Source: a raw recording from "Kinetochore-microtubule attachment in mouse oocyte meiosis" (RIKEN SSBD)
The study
The authors ask how the stability of attachments between kinetochores and spindle microtubules is regulated in time and space during meiosis I, and how this relates to stretching of the bivalents (paired homologous chromosomes). They examine Aurora B/C kinases, PP2A-B56 phosphatase, BubR1 and Cdk1.

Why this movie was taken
It is one of a set of live confocal recordings of oocytes expressing 3mEGFP-PP2A-B56ε, with or without monastrol, a kinesin-5 inhibitor that disturbs bipolar spindle formation. The set was made to follow the phosphatase subunit over time under both conditions. Which condition this oocyte had is not recorded. Left: fluorescence, a maximum projection of 25 planes 1 µm apart; green is the B56ε fusion, magenta is an unnamed marker of chromosomes or kinetochores. Right: transmitted light, middle plane only. Field 30 µm, 0.068 µm per pixel; 44 frames about 15.1 min apart, 0 to 647.6 min. The stage at the first frame and any drug timing are not recorded. Eleven frames are missing and black. Whole-field jumps are probably microscope re-centring. Images are smoothed, with gamma 0.8 and fixed contrast for this movie alone; bleaching is uncorrected, projection hides depth, and a weak channel may show mostly background.

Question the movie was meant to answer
Where is PP2A-B56ε relative to the chromosomes during meiosis I, does its level at kinetochores change with time, and does monastrol make a difference?

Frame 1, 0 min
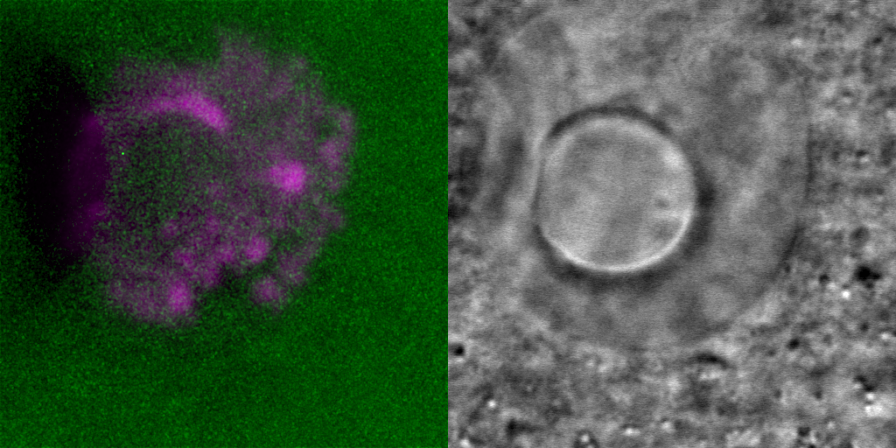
This is a mouse oocyte still in prophase I arrest, with its nucleus (the germinal vesicle) intact. Transmitted light shows the smooth nucleoplasm bounded from the granular cytoplasm, and within it one large nucleolus about 10 µm across. The chromosome or kinetochore marker fills a mottled territory with several bright clumps and an arc along the nucleolus, as expected of chromatin that has not yet condensed into separate bivalents; the clumps are probably pericentromeric heterochromatin. PP2A-B56ε is spread through the cytoplasm and largely kept out of the nucleus, with no kinetochore foci, so most of the phosphatase is separated from the chromosomes. The straight edge of the marker territory is probably an acquisition artefact.

When arrest ends, Cdk1 activation normally breaks down the nucleus, bivalents condense, and microtubules assemble around them into a spindle without centrosomes. Aurora B/C phosphorylates kinetochore proteins and destabilises microtubule attachments; PP2A-B56, recruited partly through BubR1, opposes it. In a bipolar spindle, opposing pulls stretch each bivalent; monastrol, by inhibiting kinesin-5, hinders that. The recording asks whether B56ε gathers at kinetochores and whether its level changes with time. This frame gives the pre-spindle baseline, and cannot reveal whether monastrol is present.

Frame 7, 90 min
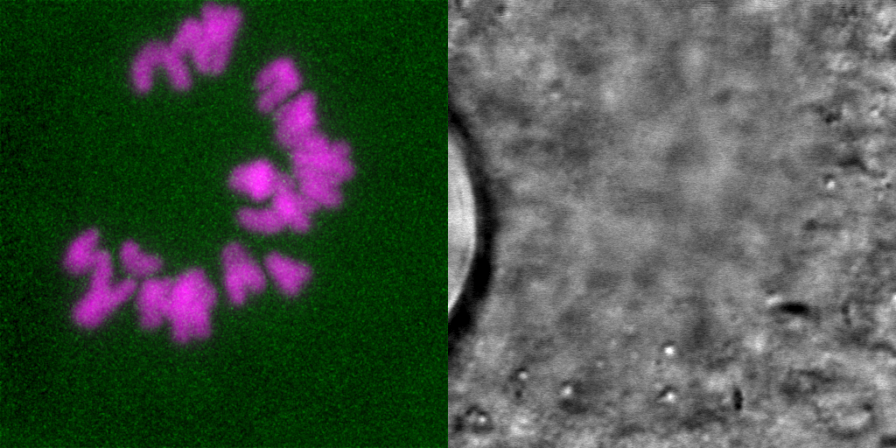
The oocyte has resumed meiosis and entered prometaphase I. By 15 min PP2A-B56ε filled the nuclear space, brighter there than in the cytoplasm, while the nuclear outline and nucleolus still persisted. The envelope had therefore probably become leaky before it collapsed, ending the phosphatase's separation from chromatin. By 30 min the nuclear boundary and large nucleolus were gone and the chromatin had condensed into one mass; this is the fast phase, expected from rising Cdk1 activity.

By 60 min the bivalents had separated into a band, which opened into an arc around a chromosome-free centre by 90 min. Unlabelled microtubules are probably pushing them outward, as known around the early microtubule ball. The marker clearly fills whole chromosomes.

B56ε remains diffuse, without resolvable kinetochore foci; its dimming could reflect redistribution or bleaching. Weak recruitment could be hidden, and this arrangement cannot distinguish monastrol from control. The earlier dark area beside the nucleus was probably the shadow of a droplet, perhaps injected oil.

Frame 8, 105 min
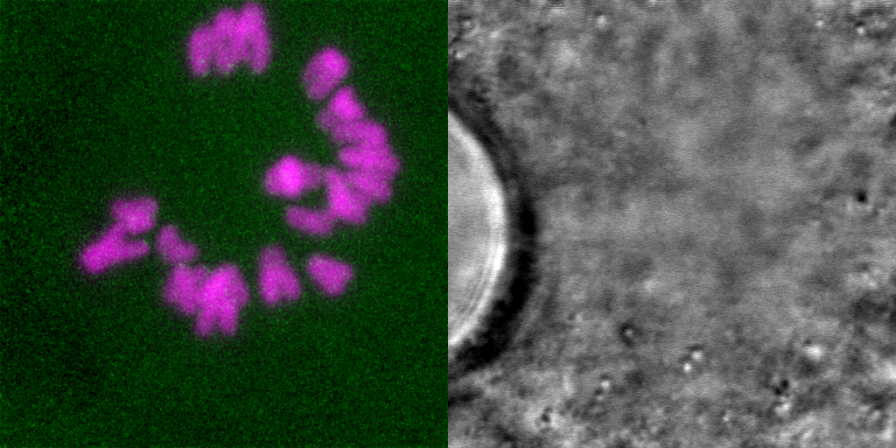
Prometaphase I has slowed. The bivalents keep their arc around a chromosome-free centre, and most neighbours hold their places once the shared displacement of chromosomes and droplet is discounted. The clearest real movement is at the open end, where the outermost group has advanced about 3 µm along the arc, narrowing the gap. Microtubule pushing and sliding probably drive this.

Several bivalents are now easier to tell apart, with long axes pointing roughly toward the centre. This suggests they are arranged around an unlabelled microtubule mass. In other mouse oocytes, such a ring or belt forms before chromosomes align on a bipolar spindle, but a monopolar array under monastrol could look similar in projection. Kinetochores have no separate marker, so neither their orientation nor bivalent stretch can be read.

PP2A-B56ε has probably begun to gather on the bivalents. Most of it is still diffuse, but faint flecks now lie over the chromosomes about twice as often as chance would put them there, and they follow the inner side of the arc. The flecks barely exceed the noise, so they show that recruitment is starting without showing which bivalents carry it.

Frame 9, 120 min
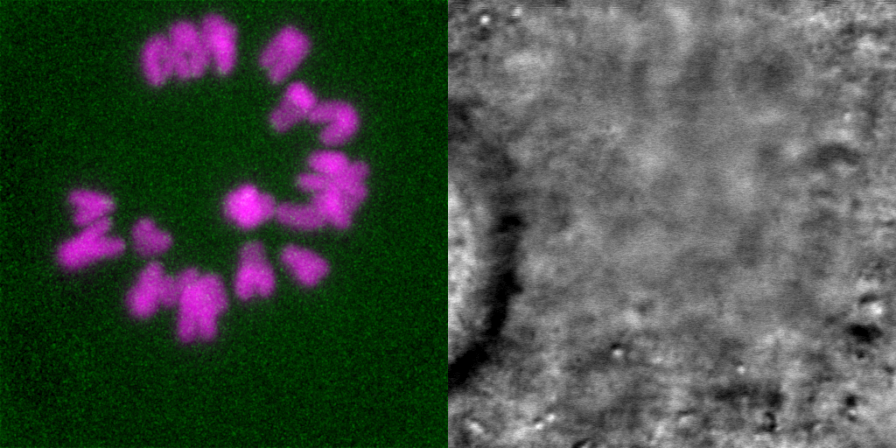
The oocyte is still in prometaphase I, and its bivalents are being rearranged locally rather than congressing onto a plate. Relative to their neighbours along the lower side, which largely keep their spacing, bivalents in the crowded part of the arc have moved apart: a bent bivalent now stands clear of the cluster. The bright inner bivalent, probably seen end-on or overlapping another, has shifted about 2 to 3 µm toward the lower side. The bivalents nearest the open end have moved roughly 1 to 2 µm.

The ring is still about 17 µm across, so the unlabelled microtubules are probably sliding chromosomes past one another around a mass of stable size. No spindle axis has emerged, and an early bipolar spindle and a monastrol monopole remain equally possible. The bent outline cannot be read as stretch without kinetochore markers.

PP2A-B56ε recruitment is still faint but no longer doubtful for the set as a whole. Roughly three quarters of the flecks that stand out from the noise now lie on bivalents, which cover only about a fifth of the field. Single foci remain too weak to assign to particular kinetochores.

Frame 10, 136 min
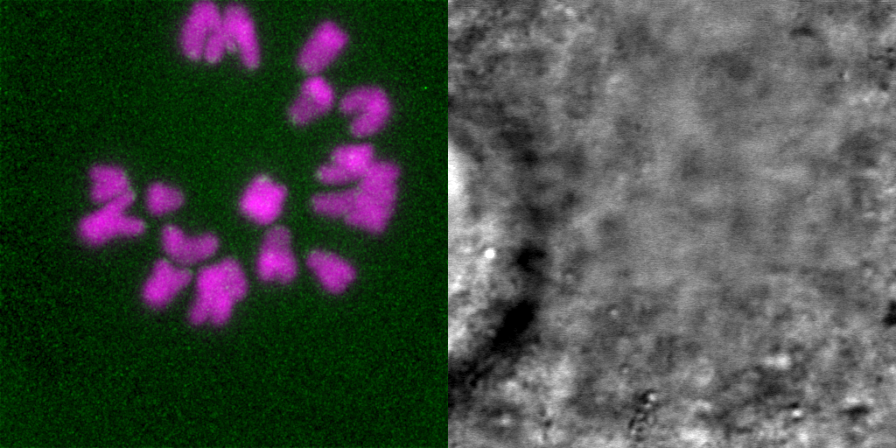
PP2A-B56ε now collects in distinct foci on the bivalents, the first that can be placed on individual chromosomes. They lie at the tips of several bivalents, mostly on the side facing the ring's centre: on the inner bivalent, on projecting arms in the crowded group, and on the newly visible curved bivalent. Mouse chromosomes carry centromeres near their ends, so this placement fits kinetochores facing an unlabelled central microtubule mass. BubR1 at the kinetochore is one likely receptor. In human mitotic cells, however, the ε isoform sits mainly at the neighbouring centromere, where shugoshin 2 binds it (PMC6398977), and foci this small cannot separate the two sites.

The bivalents are still in prometaphase, rearranging without forming a plate. Allowing for the shared displacement, the curved bivalent has separated inward from the lower cluster, a small neighbour has moved about 2 µm, and the inner bivalent has lost contact with the crowded group. Some hooked bivalents turn both ends inward, which would suit a monopole or an early ring, so monastrol remains undecided.

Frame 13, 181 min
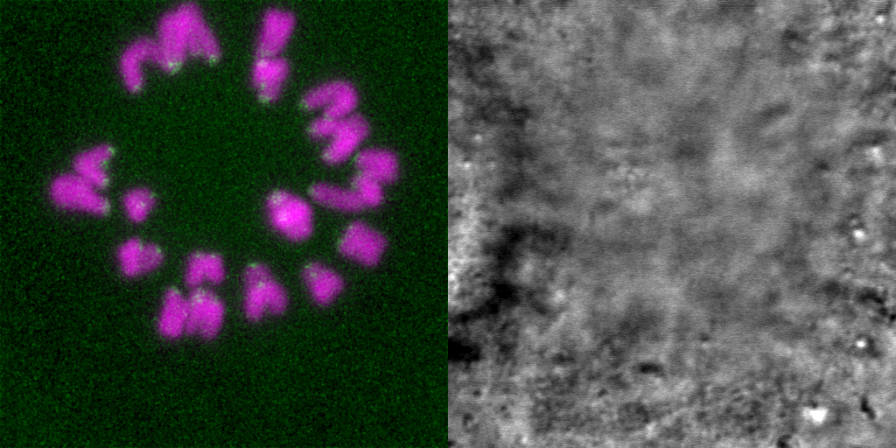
PP2A-B56ε is now clearly concentrated at or beside kinetochores. Its foci strengthen gradually at bivalent tips facing the ring's centre, and stand well above the grain on most bivalents. Bleaching would only lower the signal, and bleed-through should follow the brightest chromatin rather than the tips. The foci fit the near-terminal mouse centromeres, and the phosphatase is probably becoming able to counter Aurora B/C there, although attachment stability is not shown.

The bivalents have spread into a more even ring around a clearer centre. The curved bivalent moved outward by about 3 µm into the ring, the inner bivalent shifted toward its rim, and crowded groups loosened. Unlabelled central microtubules are probably pushing bivalents outward while orienting their kinetochores inward.

Several V-shaped bivalents point both B56ε-marked ends inward, with no plate forming. A monopole under monastrol would look like this, but so can an early ring: another oocyte of this set shows inward-facing foci around a ring and later divides. The arrangement therefore does not identify the treatment.

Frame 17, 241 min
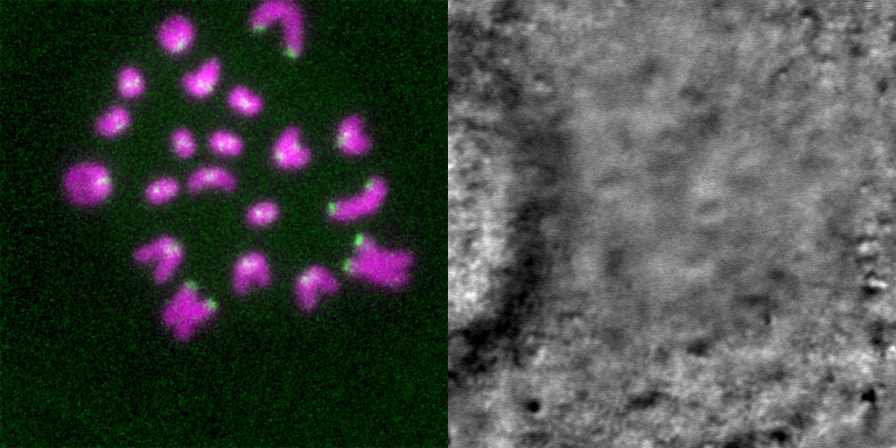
The bivalents have left their open ring and spread into a loose disc, most of this between 196 min, when the ring was still intact, and 241 min, with no usable frames between. I count about 20 separate bodies, the mouse complement of bivalents, so there is no sign that homologues have separated.

Inner bivalents are compact with B56ε over their middles, as expected if their long axes now point along the line of sight. Several rim bivalents hold B56ε at an inward apex with arms splayed outward, which would fit kinetochores stacked in depth on a spindle viewed down its axis. A shell around a monopole could project similarly, and turning of the whole array may contribute, so monastrol remains undecided.

PP2A-B56ε keeps accumulating, consistent with growing phosphatase opposition to Aurora B/C. Its foci are about a third stronger than at 196 min, and they are similarly strong at the rim and in the interior. Two of the brightest belong to one rim bivalent whose paired ends still face inward, but brightness does not generally follow position, so it gives no sign of which attachments are less mature.

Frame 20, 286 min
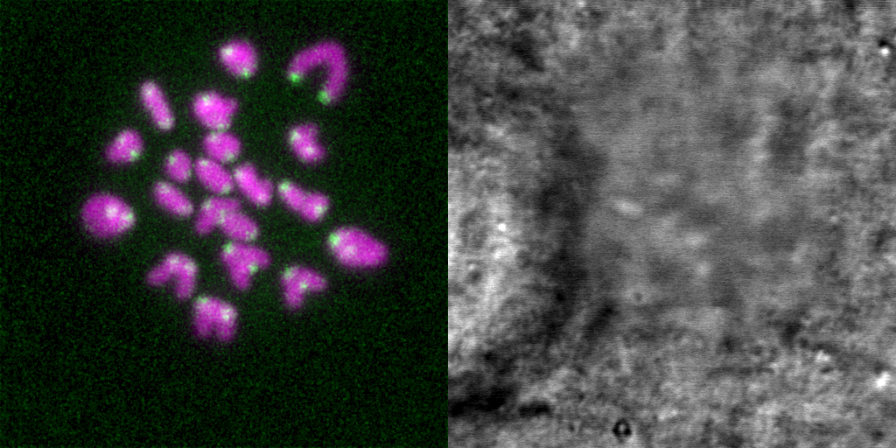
The bivalents are drawing together and many inner ones are probably becoming bi-oriented, with their paired kinetochores toward opposite spindle poles. Inner bivalents converge steadily, some halving their spacing, while the rim shrinks less. As they gather they lengthen in projection, several along a similar diagonal, with PP2A-B56ε visible toward both ends. One compact rim bivalent goes from about 2 to 3.5 µm long. This supports the 241 min reading of axes along the line of sight, on an array now tilting. Real stretch may add to the lengthening, but projection cannot separate it from turning.

A monopole would not readily give parallel bivalents with opposed kinetochores, so bipolarity, and a control oocyte, now looks more likely, though not established.

Not all have adopted this arrangement: the strongly curved rim bivalent still points both ends inward and carries the single brightest focus, though its other focus is ordinary, so phosphatase level does not clearly report orientation. A second, weaker B56ε pool is also appearing over the chromosome bodies, almost twice as strong as at 241 min while the chromosome marker stays level, so it is not simply bleed-through. No homologues have separated.

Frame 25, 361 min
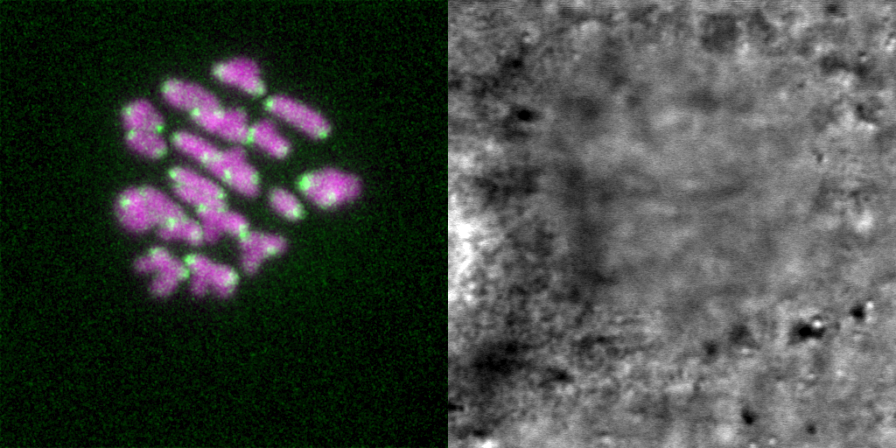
Most bivalents are now probably bi-oriented in a bipolar spindle, their long axes lying nearly parallel along one diagonal with PP2A-B56ε at both ends of many. The strongly curved rim bivalent opens first: its marked ends move apart from about 2.5 to 4.5 µm by 316 min. It is probably the straight rod beside the same neighbour at 361 min, as expected if its kinetochores came to be pulled toward opposite poles. Several rim bivalents keep splayed arms outward while their B56ε foci separate along the same diagonal, so stretch is probable, though continued tilting also contributes.

The array contracts from about 20 to 16 µm, but bivalents remain staggered rather than in a thin plate. Active monastrol now looks unlikely, although washout cannot be excluded.

B56ε stands out on elongated bivalents too. Rising recruitment could stabilise attachments: in mouse oocytes PP2A-B56 accumulates at kinetochores by metaphase I and outweighs Aurora B/C (PMC7072534). The phosphatase also now coats whole bivalents, about twice as strongly as at 286 min without any rise in the chromosome marker. RepoMan, which Cdk1 helps to bind PP2A-B56 on mitotic chromosomes (PMC4703885), is a possible anchor, untested here. No homologues have separated.

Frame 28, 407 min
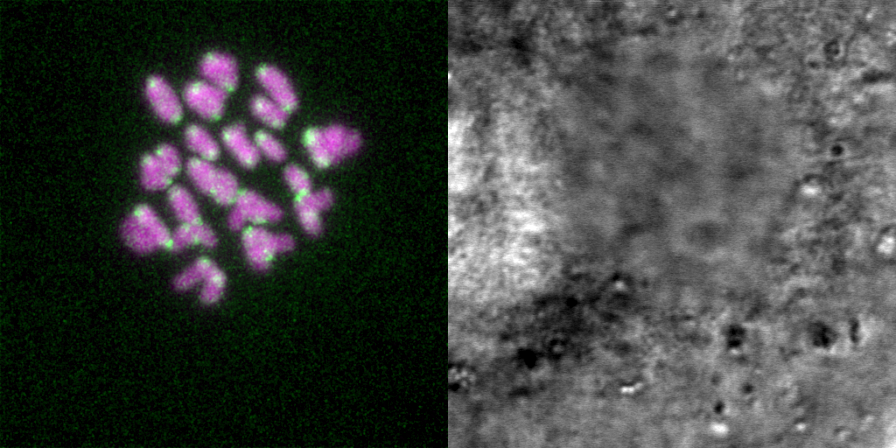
The bivalents remain probably bi-oriented, and the spindle holding them seems to be rocking rather than changing its attachments. PP2A-B56ε still marks opposite ends of many bivalents. By 392 min, however, most look shorter together: the ends of the long upper-rim rod close from about 4.4 to 3.2 µm. Between 392 and 407 min their shared axis steepens by some 30°, yet neighbours largely keep their order around a disc still 16 to 17 µm across. Turning in the plane of view would carry the whole disc around, so tilting of a spindle seen obliquely fits better. Relaxation of stretch is possible but cannot be separated from this.

The reversal weakens my 361 min inference that stretch was probable, and the staggered array may be a plate viewed partly face-on.

B56ε foci hold nearly steady, only about a tenth weaker than at 361 min, which bleaching could explain. They stand out less mainly because the pool covering the chromosome bodies stays high. The bivalent with arms splayed outward keeps one of the brightest pairs, still about 1.8 µm apart. The rise in phosphatase on the bivalents has thus levelled off. No homologues have separated, so anaphase has not begun.

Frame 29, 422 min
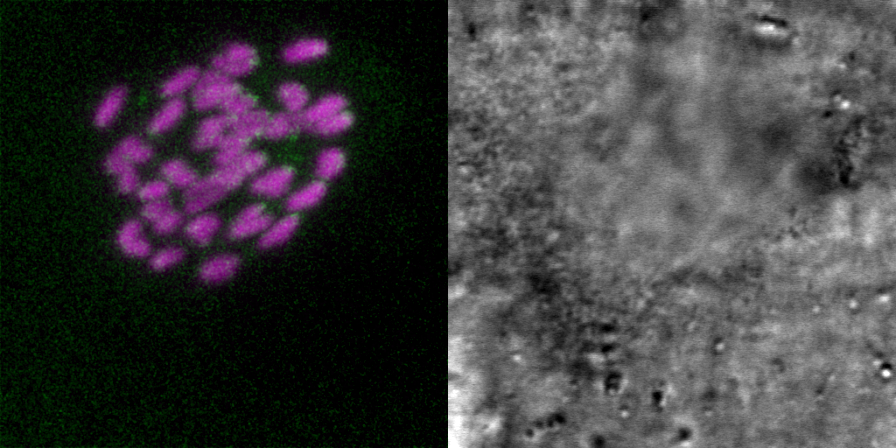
The oocyte has probably entered anaphase I. Where about 20 bivalents lay at 407 min, I can now distinguish about 30 rods, many only 2 to 3 µm long and overlapping near the middle. This approaches the 40 expected if every bivalent split into two homologues, each still a pair of sister chromatids. In other oocytes, the anaphase-promoting complex releases separase, which cuts arm cohesin. The two sets overlap within an oval of about 20 by 15 µm, as expected early in separation along a spindle viewed obliquely. Most rods share one diagonal, but it lies about 80° from the bivalents' axis at 407 min, so the whole array has also turned within this interval. Such coordinated separation supports a bipolar spindle, and so argues further against active monastrol.

PP2A-B56ε has largely left both the kinetochores and the chromosome bodies within one interval, each falling to less than half while the marker dims only slightly, too abruptly for bleaching alone. Falling Cdk1 activity is a likely cause: it weakens binding to BubR1, and in mitotic cells also releases PP2A-B56 from chromosome-bound RepoMan at anaphase onset (PMC4703885). Weak foci remain on some rods. Diffuse B56ε in gaps between chromosomes may be released protein in the spindle region.

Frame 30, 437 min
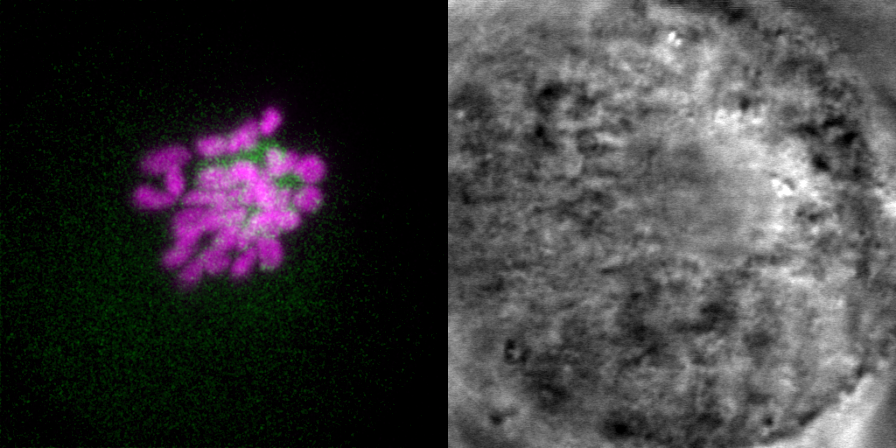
Anaphase I is probably continuing, with the chromosomes now gathered into tighter sets seen one over another. They shrink abruptly from an oval of about 20 by 15 µm to a cluster about 12 to 13 µm across. The well-spaced rods at 422 min are replaced by a crowded core with arms fanning outward along the lower side, as expected if pole-bound chromosomes lead with their kinetochores and the spindle is viewed largely end-on. No two groups are separated in this projection, and overlap prevents a count, so segregation remains inferred; clustering after a failed or incomplete separation is not excluded.

PP2A-B56ε has gathered into one compact, rounded patch about 7 µm wide over the core, filling the gaps between its chromosomes, while the outer arms carry only a few faint specks. A spindle midzone seen end-on would give such a disc. In mitotic cells, PP2A-B56 bound to KIF4A regulates the anaphase central spindle (PMC7108865), so the phosphatase is probably moving there, although no midzone marker shows it.

The cell's margin now lies in view around a smooth, spindle-sized zone. Its tight curvature could be a budding polar body or an off-centre slice, and re-centring may have brought it into view.

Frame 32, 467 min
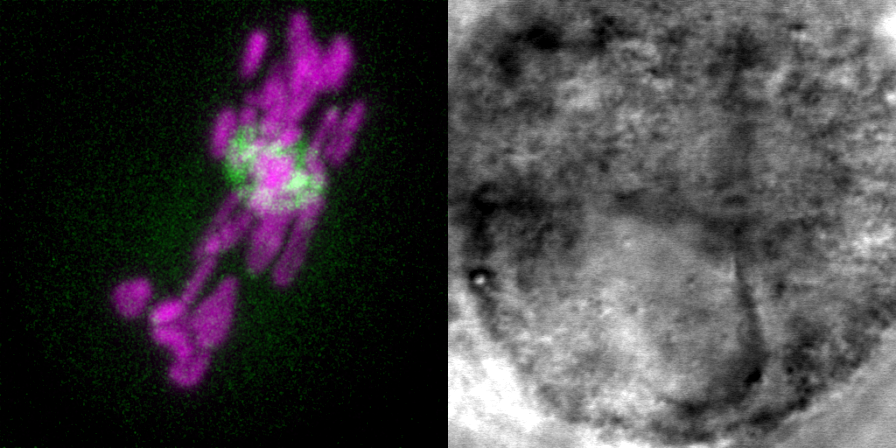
The oocyte is in late anaphase I and is probably pinching off its first polar body. Chromosomes now extend about 26 µm along one axis, rather than in a 12 to 13 µm cluster, so spindle elongation has probably combined with turning of a previously end-on spindle. In transmitted light, a smooth, organelle-poor protrusion holds the lower chromosomes, and dark clefts probably mark the furrow near the spindle's middle. This makes the failed separation I considered at 437 min unlikely.

Segregation is nevertheless disordered. Few chromosomes have reached the polar-body side, a thin, stretched one trails behind them, and others still lie in or beside the midzone. Faulty attachments or unresolved arm linkages could cause this lagging, but neither is shown.

PP2A-B56ε concentrates in a ring-like band about 7 µm wide around the midzone chromatin, brighter than the patch at 437 min. Its position between the two chromosome sets supports relocation to the central spindle, where in mitotic cells PP2A-B56 and KIF4A act (PMC7108865). A few faint foci remain on the leading chromosomes, so the kinetochore or centromere pool is depleted rather than wholly gone. Bipolar elongation argues against active monastrol, though not against washout.

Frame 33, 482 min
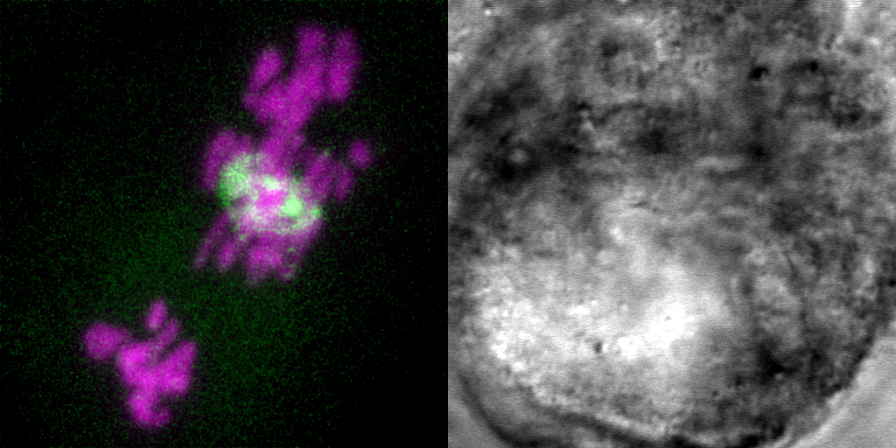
The oocyte continues a disordered anaphase I, and the leading chromosomes on the polar-body side have now broken clear of the rest. The thin chromosome that trailed behind them no longer spans the space. A gap of about 3 to 4 µm lies there instead, and the set's distance from the B56ε ring has grown from about 12 to 14 µm, so the link was probably released or drawn to one side. The upper group keeps nearly its distance from the ring, while total span grows to about 30 µm. Many chromosomes remain in the middle, so segregation is very uneven.

PP2A-B56ε stays in a patchy ring about 7 µm wide around these lagging chromosomes, not in the new gap. A stable midzone could hold it there, but association with the unsegregated chromatin is also possible, which qualifies my central-spindle reading.

The dark clefts are gone and granular cytoplasm fills the bulge. The furrow may be regressing, or the single transmitted plane may now miss it; completed cytokinesis is not shown.

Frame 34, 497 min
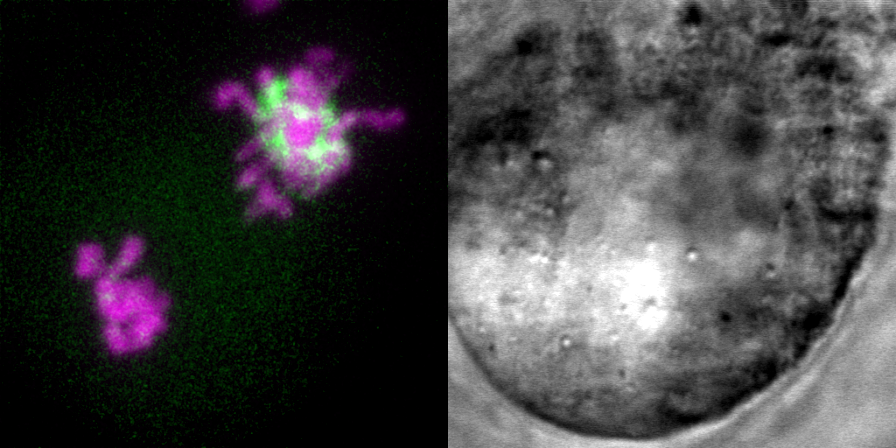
The oocyte's anaphase I now seems to be leaving a central group of chromosomes behind. The polar-body-side set has moved farther from the B56ε-marked cluster, from about 14 to 17 µm, and has packed into a clump with two protruding arms, as chromosomes commonly do late in anaphase. The opposite set, joined to the cluster at 482 min, is mostly out of view. A fragment at the field's edge, a few micrometres beyond the cluster, is probably its near margin, so spindle elongation may have pulled that side free too.

The stranded chromosomes crowd around PP2A-B56ε, with some arms splayed outward, even sideways to the spindle axis. Opposing or faulty attachments, or persistent linkages, could hold them there.

PP2A-B56ε remains in a patchy ring about 7 µm wide, absent from the widening gap, with at least as much signal as before. It may mark a compact midzone or the trapped chromatin itself. Several small foci also stand out on the clump on the polar-body side, brighter than at 482 min, so recruitment at or near kinetochores is probably already resuming there. No cleft has reappeared along the smooth, rounded margin, which favours furrow regression, though a single plane could miss it.

